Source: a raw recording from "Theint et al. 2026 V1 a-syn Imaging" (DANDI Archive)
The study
The authors inject primary visual cortex (V1) of Thy1-jRGECO1a mice with alpha-synuclein pre-formed fibrils, which seed aggregates like those of Lewy body dementias, or with a control solution, then image the awake mice through a cranial window over the following months.

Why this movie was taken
It is one of many sessions, spontaneous or with drifting gratings, collected to compare neuronal activity between groups and over time. This one is spontaneous activity before a black screen, head-fixed, 5 months after injection, upper layers of V1 (depth not given). The file does not say which injection this mouse got. jRGECO1a, a red calcium indicator, brightens in neurons and their processes when they fire; aggregates are not reported. Left: fluorescence. Right: same field, dF/F against each pixel's 30th percentile in the clip, 0% black to +60% white, smoothed; faint flickering grain is photon noise. Pixels 1.1 µm, each panel about 0.4 mm wide. Excerpt of 59.6 s (raw frames 1816-2415 of 3000, 10 Hz), 4 averaged per frame, 0.4 s apart. Frames rigidly aligned; motion in depth remains; bleaching uncorrected. No stimulus events. Not chosen for content; may be uneventful.

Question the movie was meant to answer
Which neurons or processes change in calcium signal without visual stimulation, how often, and where in the field?

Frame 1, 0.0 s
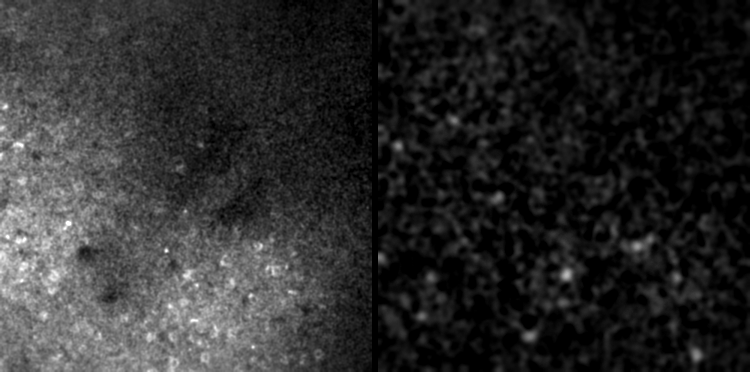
The tissue is upper-layer V1 in an awake mouse, where Thy1-driven jRGECO1a labels mainly excitatory pyramidal neurons. When such a cell fires, voltage-gated channels admit calcium; the indicator binds it and brightens within tens of milliseconds, then fades as calcium is pumped out. The fade is fast: in mice of this kind the signal halves in about 0.11 to 0.18 s after a visual response (PMC6181368), so a signal seen in several successive frames needs continued spiking. Before a black screen, firing must come from recurrent cortical, thalamic and state-related inputs, such as arousal or running. The recording probes how that ongoing activity is distributed; alpha-synuclein seeding could alter it, but this mouse's injection is unknown and one clip cannot test it.

Small ring-shaped somata, with indicator largely kept out of the nucleus, lie within a diffuse neuropil of dendrites and axons. Smaller bright dots may be processes or compact indicator deposits. Round dark gaps are probably blood vessels, while the broad dim region may lie beneath a surface vessel or under poorer optical access, so silence there is hard to judge.

Activity is now sparse: about ten compact spots, roughly soma-sized after smoothing, stand above their own baselines, the strongest among the well-labelled cells. Neuropil shows no widespread rise, arguing against a synchronous population event. One frame cannot show whether these signals are rising or decaying, and the faintest may be noise.

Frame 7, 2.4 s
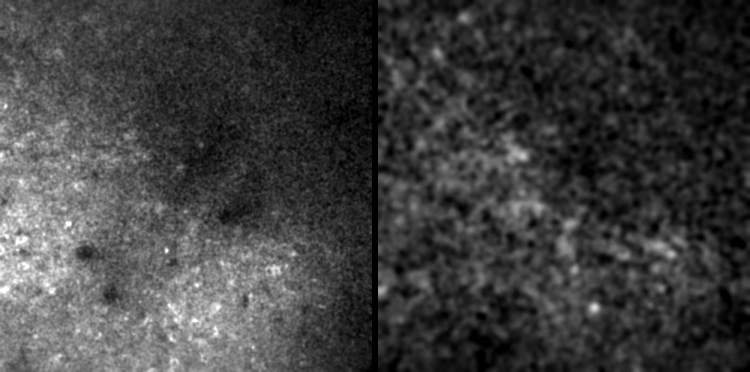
One pyramidal neuron near the lateral edge of the well-labelled zone fires a sustained burst, and then the neuropil rises across the whole field. The soma is only slightly raised at 0.0 s, bright from 0.4 to 1.2 s, fading at 1.6 s and gone at 2.0 s. Holding near peak for about a second, far longer than a single spike's transient, suggests repeated spikes keeping calcium entry ahead of extrusion. A second neuron, at the border of the dim region, flares alone at 1.6 s. Most of the other active cells were already back near baseline by 0.8 s, so somatic firing is sparse and unsynchronised.

A diffuse rise appears at 1.6 s in the tissue farthest from the lower zone and by 2.4 s reaches all of it, including poorly labelled tissue: fluorescence is about 9% above its median everywhere, somewhat more in a broad oblique band along the border of the dim region. Sideways displacement is well below a micrometre and most of the ring pattern is preserved, weakening only in the lower zone, so a shared wave of calcium in dendrites and axons is the likelier cause. In other mice, V1 neuropil fluctuates coherently over at least 200 µm (PMC5519560). Arousal or movement by the mouse could drive it, but neither was recorded, and some tissue motion may add to it.

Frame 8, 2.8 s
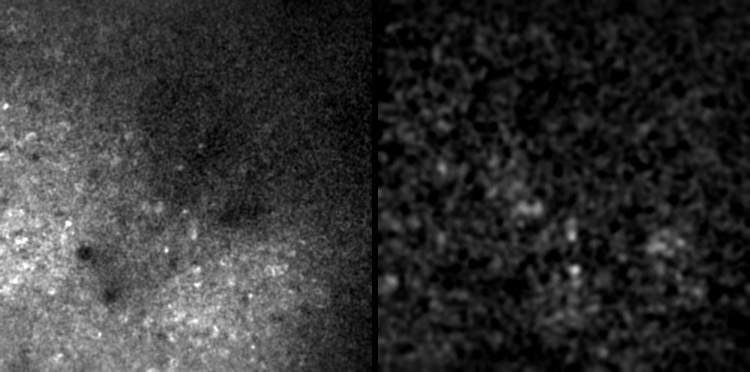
The field-wide neuropil rise mostly collapses within 0.4 s, from about 9% to 3% above the median, leaving a few compact signals. The speed does not point to movement: in these mice jRGECO1a halves in about 0.11 to 0.18 s (PMC6181368), so calcium clearance alone could remove most of a neuropil signal in one frame. The pattern of rings and persistent dots is much the same before and after, which also favours a brief neuropil event over a change of depth, though small movement is not excluded.

What remains lies partly within the former band: a paired patch, a small elongated structure and a brighter soma-sized spot near the border, plus a loose cluster farther along it. These neurons or processes are probably still firing as the shared input ends. The spot that brightens most is the best candidate for a real transient. Most of the field is near baseline, so the somatic activity left behind is local and not population-wide.

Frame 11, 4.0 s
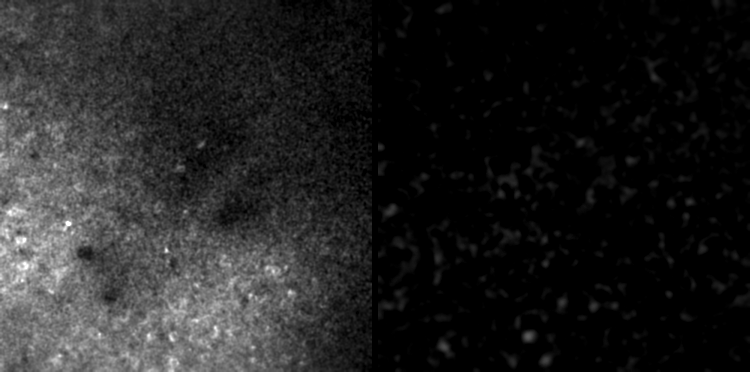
Two neurons, one near the dim region's border and one at the field's lower edge, fire clearly before the whole neuropil dims. The lower end of the small elongated structure brightens into a soma-sized spot at 3.2 s and is gone by 3.6 s. A ring-shaped soma at the lower edge also jumps at 3.2 s, stays raised at 3.6 s and is lost by 4.0 s. A rapid rise and a fall within one or two frames fit brief spike bursts with fast calcium clearance. The spot I favoured at 2.8 s lasted two frames at most, so it may be a brief burst too.

Several other cells rise modestly at 3.6 s. By 4.0 s the tissue has fallen about 6% below its median, in nearly the same proportion in well-labelled and poorly labelled areas. The persistent bright dots keep their brightness above their surroundings, and the pattern of somata is unchanged. Less excitation or more absorption by blood would have dimmed the dots as well, and a change of depth would have altered the pattern. The loss is therefore probably a real, shared fall in neuropil calcium, as synaptic drive to the area drops.

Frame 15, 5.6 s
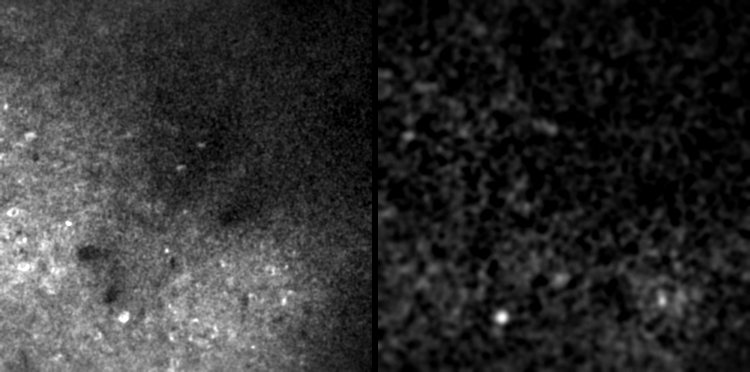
One pyramidal neuron just below the vessel gaps fires strongly as the tissue comes out of a field-wide low, while most of its neighbours do not. Its soma is barely above the grain at 4.8 s, saturates the dF/F scale at 5.2 s and is dimmer but still bright at 5.6 s. Because jRGECO1a halves well within one frame interval, a second bright frame suggests that spiking continued. Nearby bright structures do not jump with it, so refocusing is not needed.

The dimming reaches its floor at 4.4 s, about 10% below the median in every part of the field, then reverses between 4.8 and 5.2 s. At the floor, compact dots are as bright above their surroundings as before and the ring pattern is intact, so neither a change of depth nor loss of light explains it well. A brief, shared drop in neuropil calcium does, and hardly any soma is active during it. Network input seems to have paused for about a second and then returned. At 5.6 s, a soma near the lower border of the dim region brightens within a diffuse patch, perhaps with local neuropil activity.

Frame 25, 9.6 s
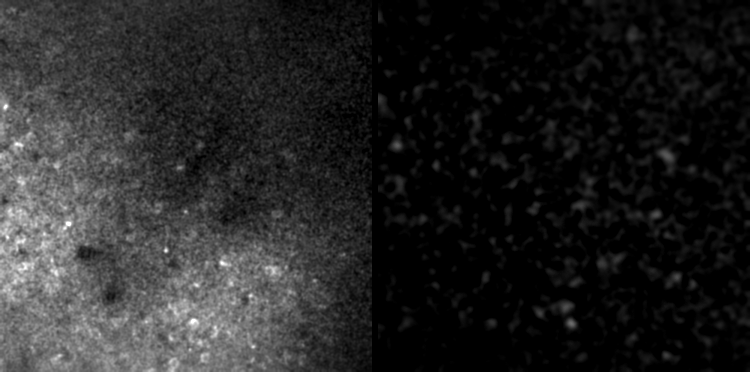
Small numbers of pyramidal neurons keep taking turns to fire, some of them more than once. The strong burst below the vessel gaps is over by 6.4 s, when two somata at the field's lower edge are raised; both are dimmer at 6.8 s and near baseline by 7.6 s. A cell near the lower border of the dim region, uncertain at 5.6 s, is stronger at 6.0 s, weaker at 6.4 s, and fires again at 7.2 to 7.6 s, so it produced two bouts within about two seconds. By 7.6 s a ring-shaped soma in the lateral cluster and another cell near that border have also brightened; all fade by 8.4 s. At 9.2 s the lateral-edge neuron that opened the clip fires again.

Neuropil rises by about 6% at 7.2 to 7.6 s, first most in the lower zone and then on the lateral side, as these cells become active. This fits shared input reaching one part of the area slightly before another. By 9.6 s the field is about 4% below its median, while compact dots and the ring pattern hold steady, so the drop is better read as reduced neuropil calcium than as another plane of tissue. Few somata are active in it.

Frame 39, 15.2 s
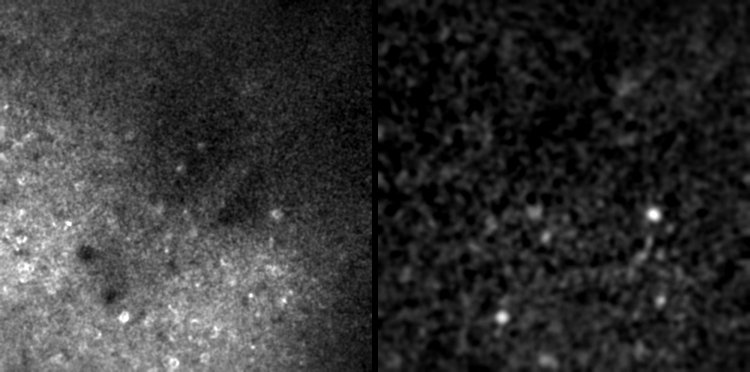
Single pyramidal neurons continue to fire in turn, and the active set changes almost completely within a second or so. A soma in the lower well-labelled zone flares at 10.4 s; by 11.6 s it is back to baseline yet still visible as one of a sharp pair of rings, as expected after a spike burst. A lower-edge neuron rises modestly at 10.4 and 12.4 s, so it may be firing repeatedly. At 14.0 s the lateral-edge neuron already active at 0.4 and 9.2 s fires strongly again and is still raised at 14.4 s, when another lower-edge cell saturates the dF/F scale; both are gone or weak by 15.2 s.

Now two somata dominate. One below the vessel gaps lies at the site that fired at 5.2 s, so the same neuron is bursting again ten seconds later. The other is at the dim region's border. A thin oblique structure near it could be its dendrite, but the connection is not resolved.

Between 12.8 and 13.2 s the field falls 7 to 8% and then recovers. Compact dots do not dim with it and the pattern of somata is unchanged, so this is probably another short, shared fall in neuropil calcium, and almost no soma fires during it.

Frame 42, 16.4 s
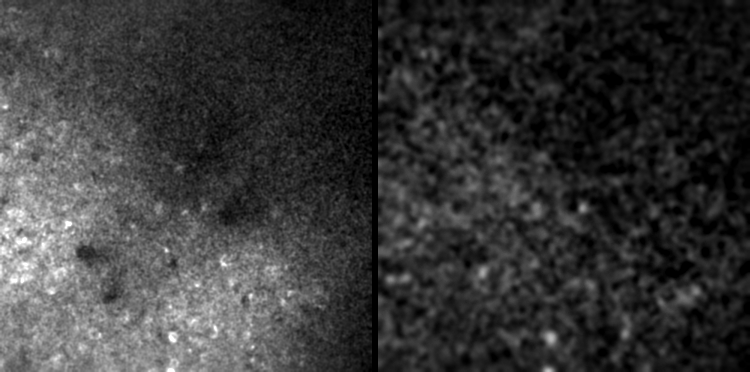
Both dominant bursts end and no comparably strong one replaces them, while neuropil calcium rises. The border soma loses most of its signal by 15.6 s; the neuron below the vessel gaps is dimmer then and at baseline by 16.0 s. With an indicator that halves in about 0.11 to 0.18 s in these mice (PMC6181368), such falls are what calcium clearance should give once spiking stops, and the somata become hard to see simply because their resting brightness is close to that of the neuropil. The thin oblique structure fades with the border soma, which fits a dendrite without proving it.

From 15.6 s a soma beside the vessel gaps, in the lateral cluster, is modestly raised, at the site that fired at 7.6 s. A lower-edge soma is raised at both 16.0 and 16.4 s, and a second one joins it by 16.4 s. Diffuse fluorescence climbs to about 6% above the median across the field, most on the lateral side. Compact dots do not brighten with it and the ring pattern is stable, which favours shared neuropil activity, perhaps with arousal, over movement in depth.

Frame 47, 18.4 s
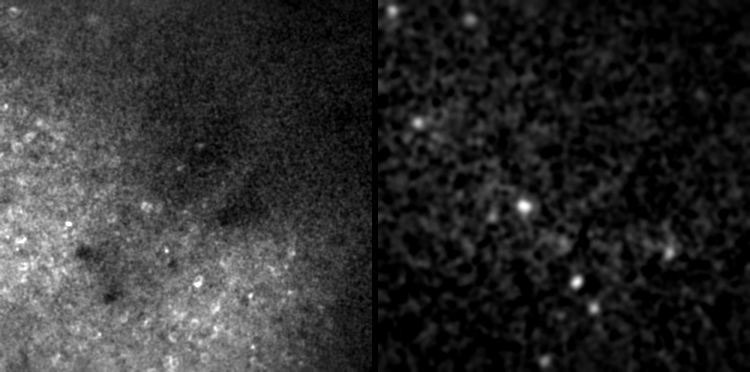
A brief lull in somatic firing gives way to several pyramidal neurons firing within about a second, the densest scattering of compact signals since the start. The raised lower-edge soma is nearly back to baseline by 16.8 s while its outline stays visible, as expected after a real transient, and until 17.6 s only weak spots remain.

At 18.0 s, a soma toward the dim region's border, faint at 17.6 s, flares and is nearly gone by 18.4 s; the same site flashed at 1.6 s. A ring-shaped soma in the lower well-labelled zone rises at 18.0 s and is stronger at 18.4 s, while a weaker lateral-cluster cell holds; these are the best candidates for sustained bursts. Another soma near the border becomes the strongest at 18.4 s, with weaker ones at the lower edge and in the poorly labelled region.

Neuropil was already raised, about 5% above its median at 18.0 s and most on the lateral side, and subsides to 1% at 18.4 s with several cells still bright. Shared input could have depolarised many neurons and brought a few to threshold. A diffuse patch with curved outlines at 18.0 s is gone by 18.4 s; local tissue movement may have contributed there.

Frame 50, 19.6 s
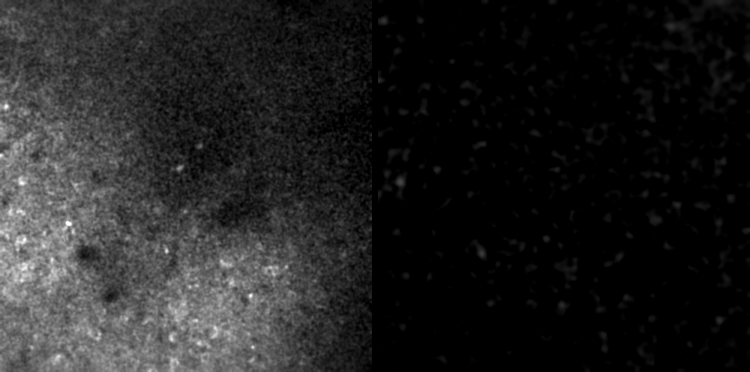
The scattered firing seen at 18.4 s ends as the whole tissue quietens. By 18.8 s the soma near the dim region's border has lost its signal, while the ring-shaped neuron in the lower well-labelled zone is much dimmer, both at the pace of calcium clearance after spiking stops. One soma on the far side of the lower zone remains modestly raised at 18.8 s, then disappears by 19.2 s. A weak elongated signal near the border also lasts only one frame, too brief to call dendritic activity.

Diffuse fluorescence falls about 4% below its median by 18.8 s and 7% by 19.6 s, in similar proportion in well-labelled and poorly labelled tissue. Compact dots keep their brightness above their surroundings, and the pattern of rings and vessels is unchanged. More blood in dilated vessels would absorb the dots' light as well, and in V1 such effects averaged only about 1% at running onset (PMC12119086). A depth shift should change the pattern. Lower neuropil calcium is the better explanation, and with almost no soma active, this looks like a real pause in network drive, although weak firing would escape detection.

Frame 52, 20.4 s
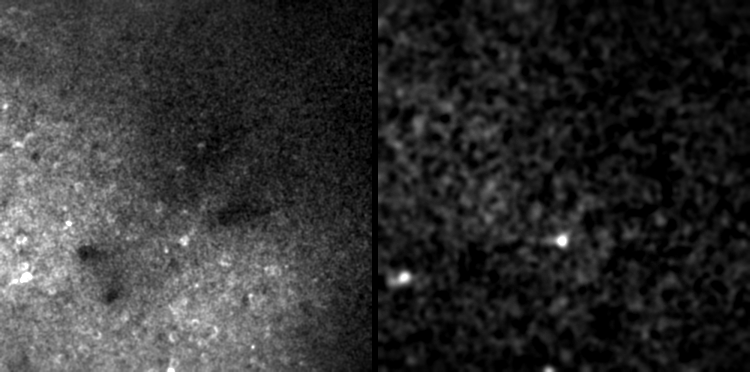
Two pyramidal neurons fire strongly as neuropil activity recovers, one after the other. The first, beside the vessel gaps in the lateral well-labelled zone, brightens at 20.0 s while most tissue is still below baseline, then climbs further by 20.4 s. It lies at the site that fired at 7.6 s. A nearby ring stays visible throughout, so continued calcium entry during a spike burst explains this rise better than refocusing. A weaker patch adjoining its soma by 20.4 s may be a neighbouring cell or a process.

The second, at the dim region's border, goes from little signal to very bright within 0.4 s. It is the site that flared at 18.0 s, so this neuron bursts on both sides of the quiet period. A faint extension from it could be a proximal dendrite, but is not resolved. A lower-edge soma also rises, while two weak lower-zone signals from 20.0 s have gone.

Diffuse fluorescence returns almost everywhere, from about 7% below the median at 19.6 s to 2% above it, slightly more on the lateral side. The compact dots do not brighten with it, so neuropil calcium has probably returned as shared input resumes.

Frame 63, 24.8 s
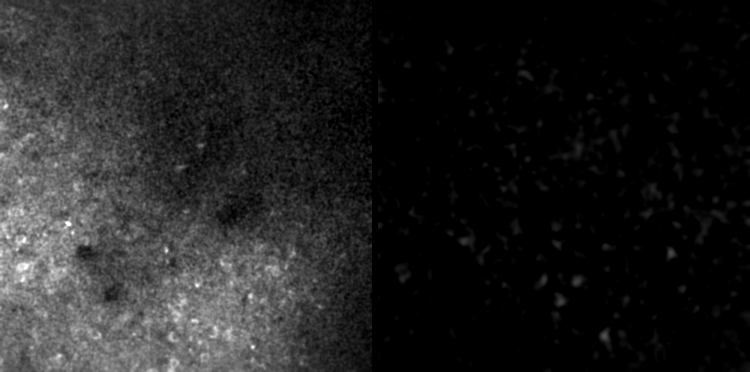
Single pyramidal neurons again fire briefly in turn, until neuropil activity falls once more. Both strong bursts are over by 21.2 s, when a weak diffuse rise of about 4% spans even poorly labelled tissue, as shared neuropil input would produce.

A ring-shaped soma on the far side of the lower zone is raised at 22.0 and 22.4 s and back to baseline by 23.2 s, with its outline still faintly visible; the same site flared at 10.4 s. At 22.4 s a neuron at the border joins it and becomes the brighter of the two, peaking at 22.8 s and gone by 23.2 s, with a weaker candidate near the lower edge. A lateral soma then fires strongly at 23.2 s and is gone by 24.0 s. At 24.0 and 24.4 s the neuron beside the vessel gaps fires again, standing about as far above its surroundings as at 20.4 s.

By 24.8 s the whole field is about 7% below its median, in similar proportion everywhere. Compact dots and the ring pattern are little changed, so the neuropil itself has probably lost calcium, and hardly any soma is active.

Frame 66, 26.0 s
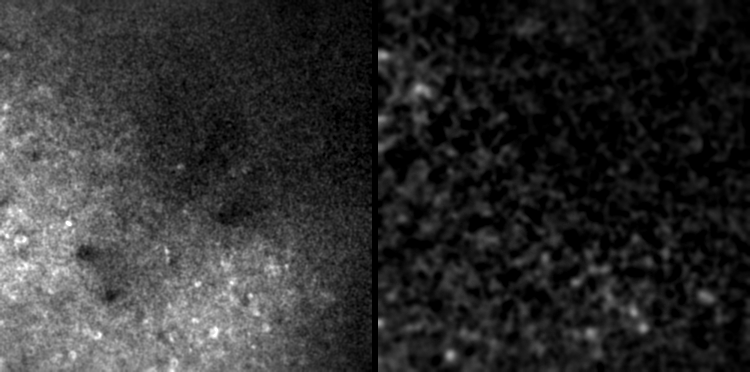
Neuropil activity reaches a low at 25.2 s, about 10% below the median, and returns across the whole field within 0.4 s. During the low the compact dots keep their brightness and the ring pattern is intact, so this part is probably a real, shared fall in neuropil calcium with firing nearly absent.

The recovery is different. At 25.6 and 26.0 s the tissue pattern changes in all the well-labelled areas, with a sideways shift of about half a micrometre, and by 26.0 s small structures in the dim region fade. The tissue has moved a little, perhaps because the mouse moved. A body movement could raise arousal and neuropil input at the same moment, so the returning signal probably mixes calcium with displacement.

One lower-edge neuron stands out at 25.6 s and is weaker by 26.0 s, with its outline still visible, which fits a modest spike burst whose calcium is being cleared. By 26.0 s several cells in the lower zone rise weakly; one already had a visible ring before the recovery, making it a better candidate for real firing. A broader lateral patch could be a cell or local neuropil. None matches the earlier strong bursts, and displacement may have made some signals appear together.

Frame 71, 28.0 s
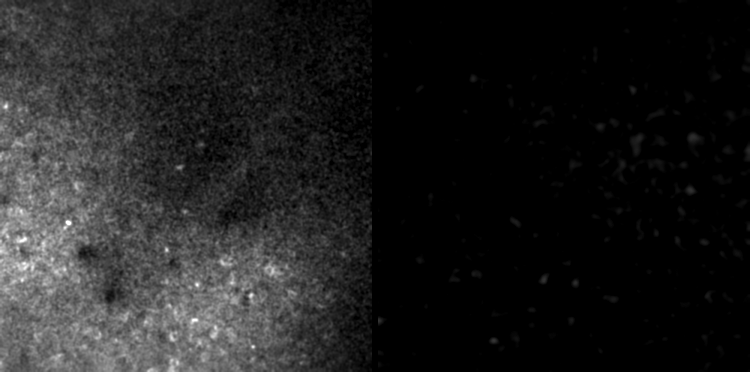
Several pyramidal neurons fire almost together, then neuropil activity falls again. At 26.8 s, a soma just beyond the vessel gaps in the lower zone saturates the dF/F scale; one at the lateral edge is nearly as strong, another near the dim region's border is only a little weaker, and a fainter cell rises in poorly labelled tissue. The vessel gaps and persistent bright dots hold steady from 26.4 s, so spike bursts explain the strongest signals better than refocusing, although the tissue pattern has not yet fully returned and may favour some cells. Neuropil rises mildly on the lateral side while the dim region stays low, so shared local input is possible.

By 27.2 s the lateral-edge signal is gone. The lower-zone and border somata keep weak signals, as expected while calcium is cleared. A diffuse patch beside the lower-zone soma at 27.6 s is offset from it, so it may be a neighbour.

The field falls stepwise to 28.0 s, by then about 10% below its median and in nearly the same proportion in well-labelled, poorly labelled and far-side tissue. The tissue pattern is back to normal and the compact dots are undimmed, so a shared loss of neuropil calcium explains this better than another depth shift.

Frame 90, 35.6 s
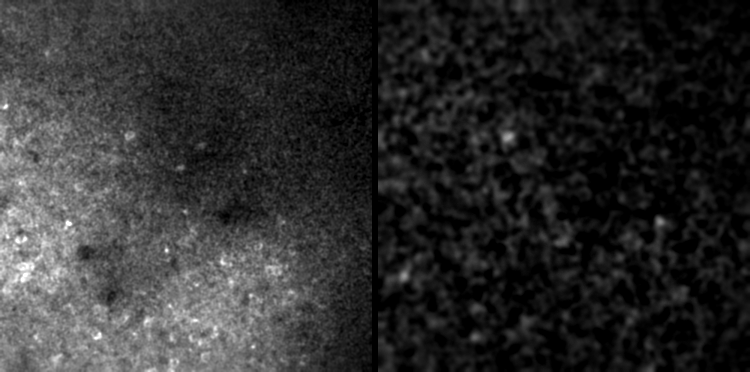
One pyramidal neuron at the lower edge departs from the brief, alternating firing seen so far. Its ring-shaped soma is bright at 29.2 s, stronger at 30.8 to 32.0 s, and back near baseline by 33.2 s. Because jRGECO1a halves in about 0.11 to 0.18 s in these mice (PMC6181368), more than three seconds of raised signal needs continued or repeated spike bursts. Tissue around it is mostly below baseline at 30.4 s, and its outline is still visible at 35.6 s without the extra signal, so refocusing alone is unlikely.

Two neighbours in the lower zone join it at 30.8 to 31.2 s. As it falls quiet, another neuron near the border on the far side fires strongly at 32.8 s and is weaker at 33.2 s, with weaker spots along the border. The lateral-edge neuron that opened the clip fires at 33.6 to 34.0 s. At 34.8 s the far side of the lower zone becomes active as a group: several somata brighten together while neuropil there rises 7 to 9% and the lateral tissue stays near its median. Shared local input could recruit them. By 35.6 s that group is quiet, a lateral-cluster soma is modestly raised and a ring toward the dim region brightens.

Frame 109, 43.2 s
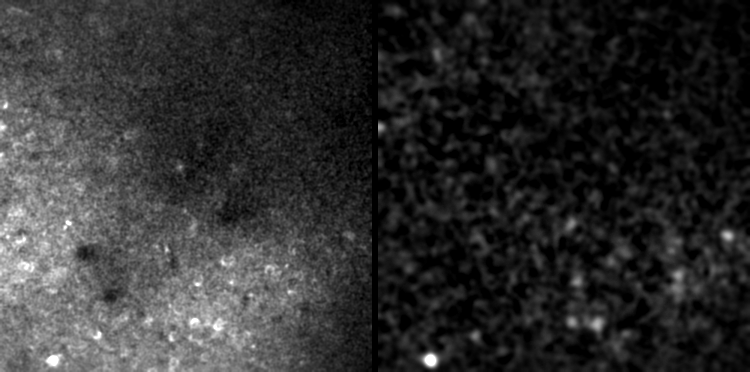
Pyramidal neurons keep firing in quick succession, then several become active together around one strong burst. A soma in the lower well-labelled zone fires at 36.8 to 37.2 s and is quiet by 38.0 s; as it fades, another in that zone saturates the dF/F scale at 37.6 s, and a ring toward the dim region fires at 38.4 s. Two lateral-edge somata are bright at 39.2 s and back to baseline by 40.8 s. At 40.4 s two cells, one at the border and one beyond the vessel gaps, fire strongly.

Neuropil activity moves as well, from upper lateral tissue at 39.2 s to the lower zone at 40.4 s, where it is about 9% above its median while lateral tissue is raised only 3%. Sequential recruitment of neighbouring inputs could do this; displacement is a weaker explanation because the compact dots stay constant. The field then dips to about 5% below its median at 41.2 s, and the lower-edge neuron that fired for over three seconds from 29.2 s fires again at 41.6 s.

By 43.2 s another lower-edge neuron saturates the dF/F scale. The 36.8 s site is active again, now with its neighbour, and weaker signals rise on the zone's far side and at the border. Shared input could recruit this group.

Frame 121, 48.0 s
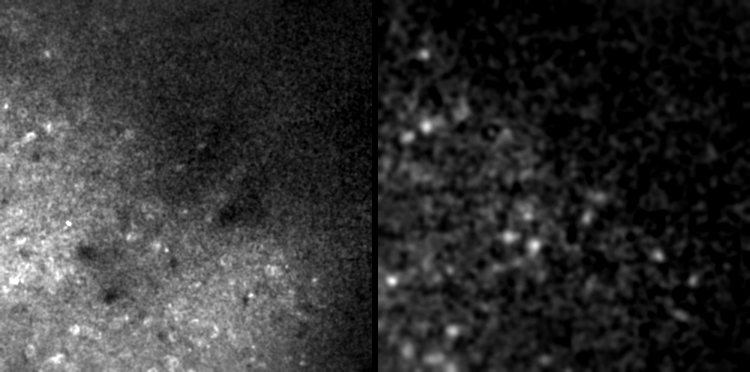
Pyramidal neurons return to firing one or two at a time, then a lateral group becomes active together. The saturating lower-edge burst is nearly over by 44.0 s, when another soma in the lower zone flares while neuropil is raised about 6% across the field; this soma peaks at 44.4 s, remains raised at 44.8 s and is quiet by 45.6 s, so it fired for close to a second. A ring-shaped soma bordering the dim region rises weakly at 44.8 s and more strongly at 45.6 s, is nearly quiet at 46.4 s, and fires again most strongly at 47.6 s, its fourth bout after 35.6 and 38.4 s.

A mild rise in lateral tissue at 47.2 s is followed at 48.0 s by many compact signals, from the lateral cluster to the lower edge and near the vessel gaps. Lateral neuropil rises there to about 8% above its median while the far side stays near or below it, so shared local input is the likeliest cause. A faint oblique streak near one bright soma might be a dendrite. Compact dots do not change, but the tissue pattern weakens slightly around the vessel gaps and lower zone, so a small displacement may have helped to reveal some members.

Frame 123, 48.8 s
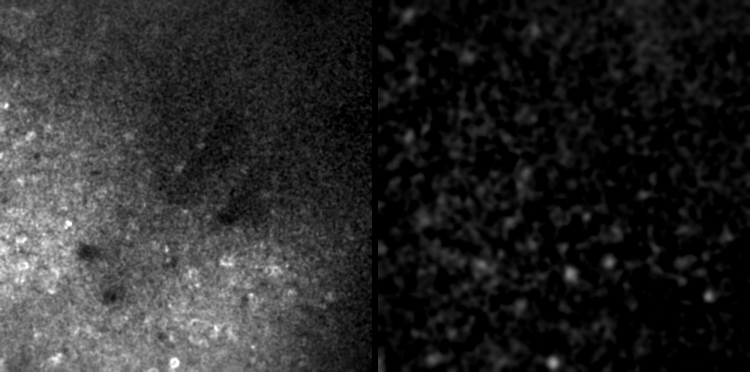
The lateral group breaks up within 0.8 s, its members fading at different times, which argues against one sustained synchronous event. The lateral-edge signal is gone by 48.4 s. Of the bright pair near the vessel gaps, one soma is lost by then, while the other stays strong and fades by 48.8 s. In the lateral cluster one cell dims as its neighbour holds, and both are nearly quiet by 48.8 s. Such staggered losses fit neurons that stop spiking at different moments, each signal clearing within a frame or two. Lateral neuropil subsides over the same interval, from about 8% above its median to near it, as a local input ends. The oblique streak vanishes while its soma is still bright, which weakens my dendrite reading.

Activity now sits in the lower zone. A lower-edge ring-shaped soma is raised at both 48.4 and 48.8 s, and a lower-zone soma, faint at 48.4 s, strengthens; both are probably firing. A far-side ring brightens at 48.4 s and is back near baseline by 48.8 s with its outline still visible, favouring a brief burst; this site also flared at 10.4 and 22.0 s.

